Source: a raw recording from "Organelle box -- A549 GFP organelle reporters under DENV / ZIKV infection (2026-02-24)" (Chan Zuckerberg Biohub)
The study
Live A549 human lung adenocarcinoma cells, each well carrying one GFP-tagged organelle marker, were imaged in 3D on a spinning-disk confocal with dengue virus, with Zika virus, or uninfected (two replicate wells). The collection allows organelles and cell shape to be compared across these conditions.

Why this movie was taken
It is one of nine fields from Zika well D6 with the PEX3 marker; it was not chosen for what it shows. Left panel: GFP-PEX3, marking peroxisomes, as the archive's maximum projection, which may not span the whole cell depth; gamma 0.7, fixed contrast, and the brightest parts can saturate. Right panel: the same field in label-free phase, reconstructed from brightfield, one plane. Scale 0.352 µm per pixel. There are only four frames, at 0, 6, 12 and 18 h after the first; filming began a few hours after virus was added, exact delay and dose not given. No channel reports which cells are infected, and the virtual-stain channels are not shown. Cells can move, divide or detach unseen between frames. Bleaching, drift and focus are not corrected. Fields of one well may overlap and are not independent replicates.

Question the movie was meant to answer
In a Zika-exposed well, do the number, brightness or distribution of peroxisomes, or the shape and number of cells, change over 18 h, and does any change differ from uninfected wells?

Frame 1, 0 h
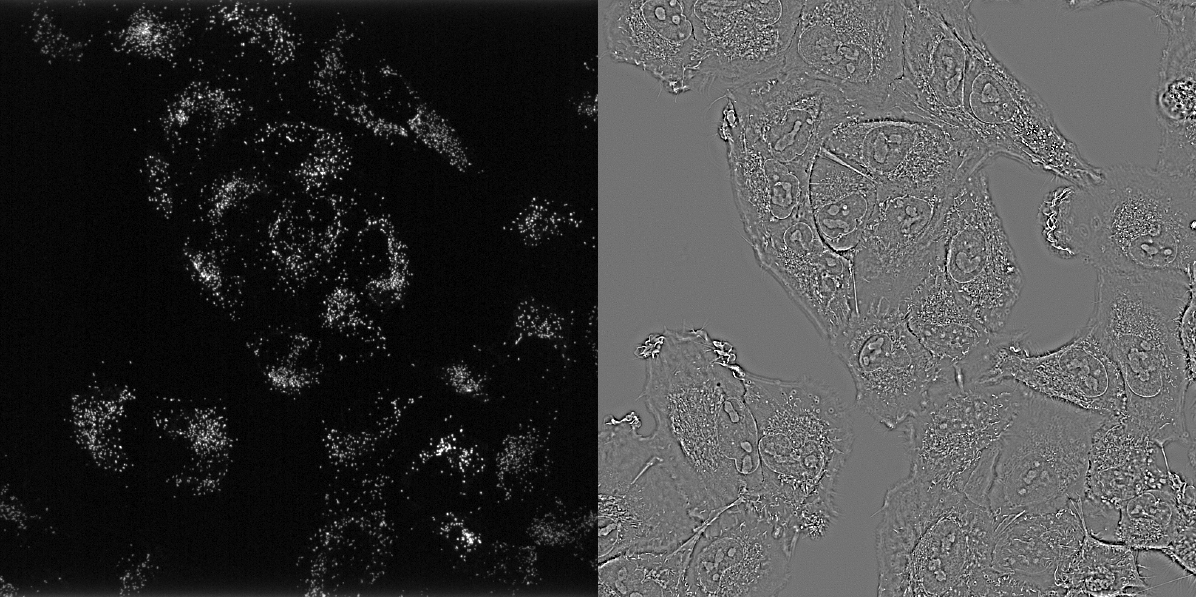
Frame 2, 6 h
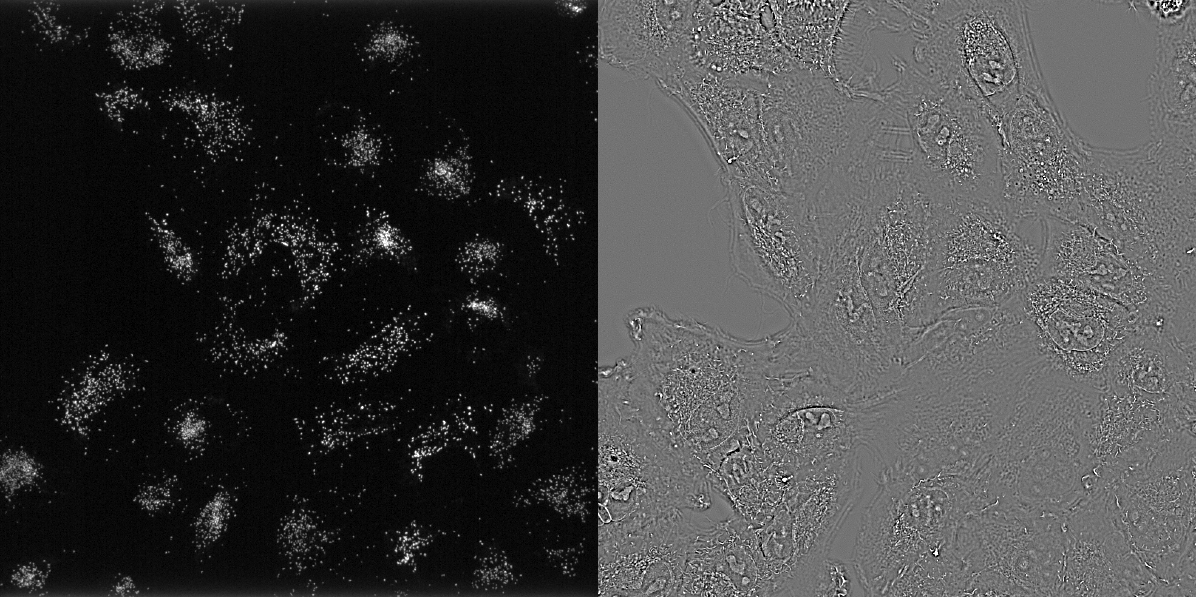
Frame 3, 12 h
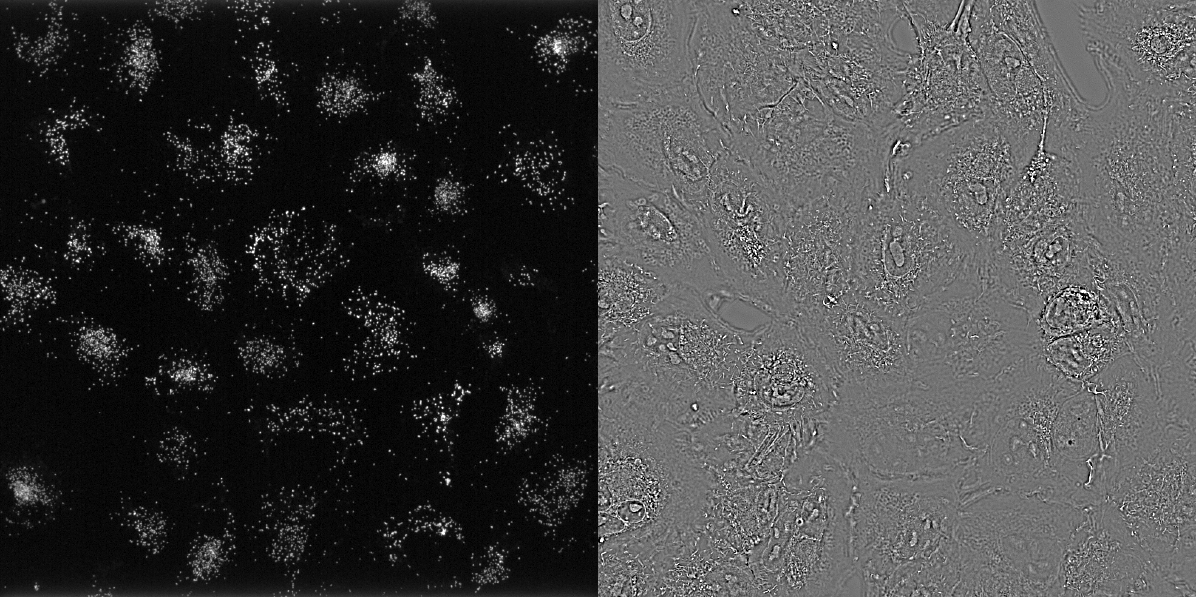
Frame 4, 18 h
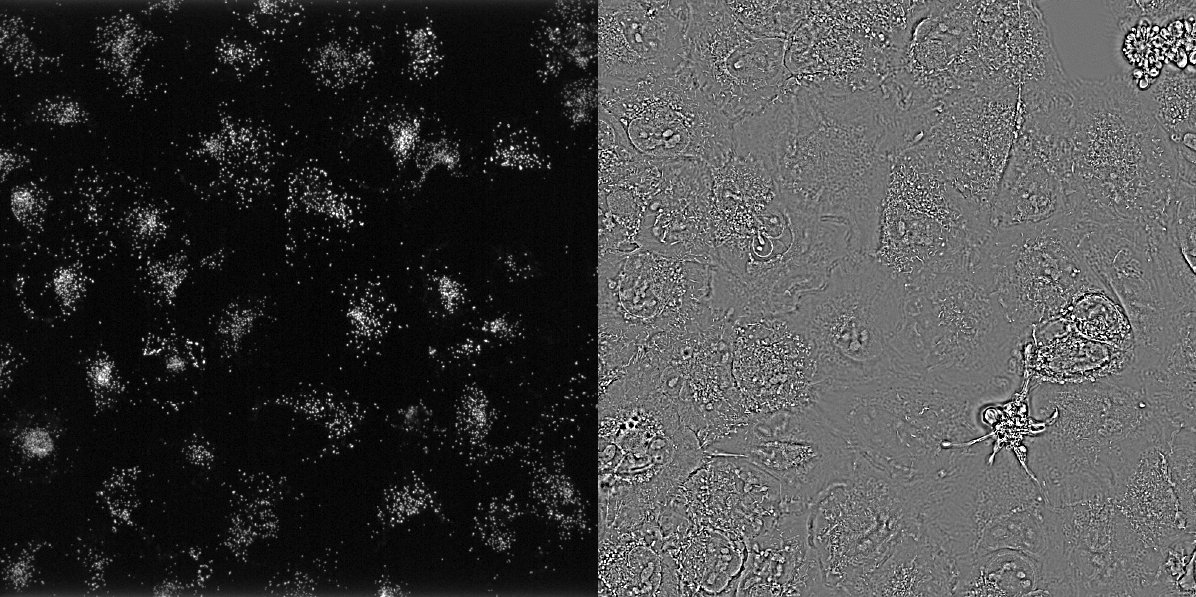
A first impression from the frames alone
Peroxisomes condense into a ball surrounded by nucleus-like compartments. The PEX3 cluster at this site is compact at 6 h, tighter at 12 h, and a dense ball at 18 h. By 18 h the phase shows rounded compartments that look like nuclei or nuclear lobes around it, plus small vacuoles or droplets. Two explanations fit. A multinucleate cell may be gathering peroxisomes around pooled centrosomes, or flavivirus-driven remodelling of ER and cytoskeleton beside the nucleus may be trapping them and deforming the nucleus. The second would be a peroxisome phenotype limited to single cells, which fieldwide counts would miss. Infection is not reported, and the cell's identity across 6 h gaps is inferred.

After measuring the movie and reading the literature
Peroxisome ball ringed by nuclear lobes, also uninfected
In one cell of a Zika-exposed well the peroxisomes sit in an unusually round ball between nucleus-like lobes; clusters held between lobes also occur in uninfected cells, though none of those measured was as round and sharp-edged, so a virus effect is not shown.

First, what is untested: nothing marks infected cells, DNA, centrosomes or ER, so no cause can be assigned.

One cell at the lower-left margin of a Zika-exposed field has a compact group of peroxisomes beside its nucleus at 6, 12 and 18 h. Its total GFP hardly changes (185, 192, 196 units), which supports following one cell, although the 6 h cluster is cut by the image edge and identity is inferred.

The reported progressive condensation is only partly right. From 12 to 18 h the half-light radius stays near 3.7 µm, peak density falls slightly and the thresholded area rises. What changes is the outline, which becomes a sharp disc (circularity 0.50, 0.88, 0.96). At 18 h it lies between nucleus-like profiles, at least one with a nucleolus-like body, below dark round bodies.

Does the layout need virus? No. Among 72 randomly sampled clusters at 18 h, scored with condition hidden, nuclear lobes or nuclei lay on two or more sides of 4 of 24 in Zika fields, including this cell, 3 of 36 in uninfected fields and 0 of 12 in dengue (p = 0.42, Zika against uninfected). The uninfected cases all came from well A6 (0 of 12 in well B6), I recognised two tiles, and the sample cannot exclude a twofold excess.

The ball itself is unusual. Judged by roundness, solidity, edge and size together it was matched by 0 of 308 to 317 uninfected clusters at three thresholds; one other match, at one threshold, was in another field of the same Zika well. The cut-offs came from this cell, so its extremity is partly built in. Its size and density are ordinary. Cell rounding in a maximum projection could stack peroxisomes into such a disc.

I favour ordinary gathering near the cell centre in a cell with an irregular or multiple nucleus (55%). A viral explanation remains open (33%). Zika condenses ER into a toroidal or spherical viroplasm beside a bean-shaped nucleus by 24 h (PMC8699624). In A549 cells its replication vesicles cluster at the microtubule-organising centre, and in West Nile infection mitochondria gather there (PMC13288479). Published Zika work on peroxisomes concerns loss of number (PMC6678468; PMC8874546); this cell's signal did not fall. What would be new is peroxisomes packed at that site, from one cell.

No paper accompanies the data and the record reports no result. The decisive test is a blind count across all 35 PEX3 fields with preset criteria, then staining for NS3, ER, pericentrin and DNA.

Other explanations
(1) Zika viroplasm or aggresome beside the nucleus carrying or enclosing peroxisomes and denting the nucleus, about 33%. For: published viroplasm is juxtanuclear by 24 h, 19% spherical, with bean-shaped nucleus (PMC8699624); about 80% of Zika-infected A549 cells have asymmetric vesicles at 24 h (PMC13288479); the only second strict ball, at one threshold of three, is in Zika. Against: infection is unmarked, layout not significantly enriched, peroxisomes not reported there. (2) Dying or rounding cell as sole cause, about 8%. For: high phase contrast, dark round bodies at 18 h. Against: nuclear outlines kept, cluster already compact at 12 h. (3) Overlapping cells, vacuoles mistaken for nuclei, or wrong identity across 6 h gaps, about 4%. For: one phase plane, no DNA. Against: nucleolus-like bodies in some profiles, near-constant GFP total.

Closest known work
Nearest: PMC8699624 (opened, passages): Zika in SNB19 cells condenses ER into a toroidal (60%) or spherical (19%) viroplasm beside a bean-shaped nucleus at 24 h, centrosome in the toroid core. Same: rounded juxtanuclear body, distorted nucleus. Differs: ER and viral proteins; no organelle peroxisome hit in word search. PMC13288479 (opened, passages): Zika and West Nile in A549; vesicles gather at the MTOC in a vimentin cage; mitochondria condense with them (shown for West Nile). Same cell line and geometry; the peroxisome search returned no relevant passage. PMC6678468 (opened, passages): Zika lowers peroxisome number; clustering not described in passages seen. PMC8874546 (opened, passages): Zika capsid lowers peroxisome abundance in A549; no ball in passages seen. PMC13517270 (abstract opening only): NS3-driven replication-compartment-like structure. PMC10766649 (abstract only): SUN2 and cytoskeletal rearrangement. Left as new, if viral at all: peroxisomes packed in a sharp ball at this site; one cell.

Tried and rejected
Tests that cannot be run here: infection state (NS3/envelope), ER, centrosome and DNA stains, z-stack, virtual nuclear channel. Progressive densification: rejected for 12 to 18 h. Saturation: rejected. Field-wide bleaching or gain loss: field GFP rose. Field-wide Zika compaction: medians overlap. Enrichment of the layout in Zika: not shown, 4 of 24 versus 3 of 36. Projection: GFP is a maximum projection that may miss depth, so cell rounding could stack peroxisomes into a smaller, rounder disc and the phase plane need not be the ball's plane; this could produce the roundness and cannot be excluded. Display smoothing and threshold affect the outline, but the target stays extreme at three thresholds. In an earlier shuffled montage of 34 compact clusters the closest-looking by eye were mostly Zika (31, 14, 19), while horseshoe or rosette nuclei (17, 8, 27, 26) were uninfected; informal and single reader. Looser shape match gave four others: DENV_3, uninfected1_3, ZIKV_3, ZIKV_6. ZIKV_8, ZIKV_2, DENV_7 and uninfected2_3 not opened (limit of five).

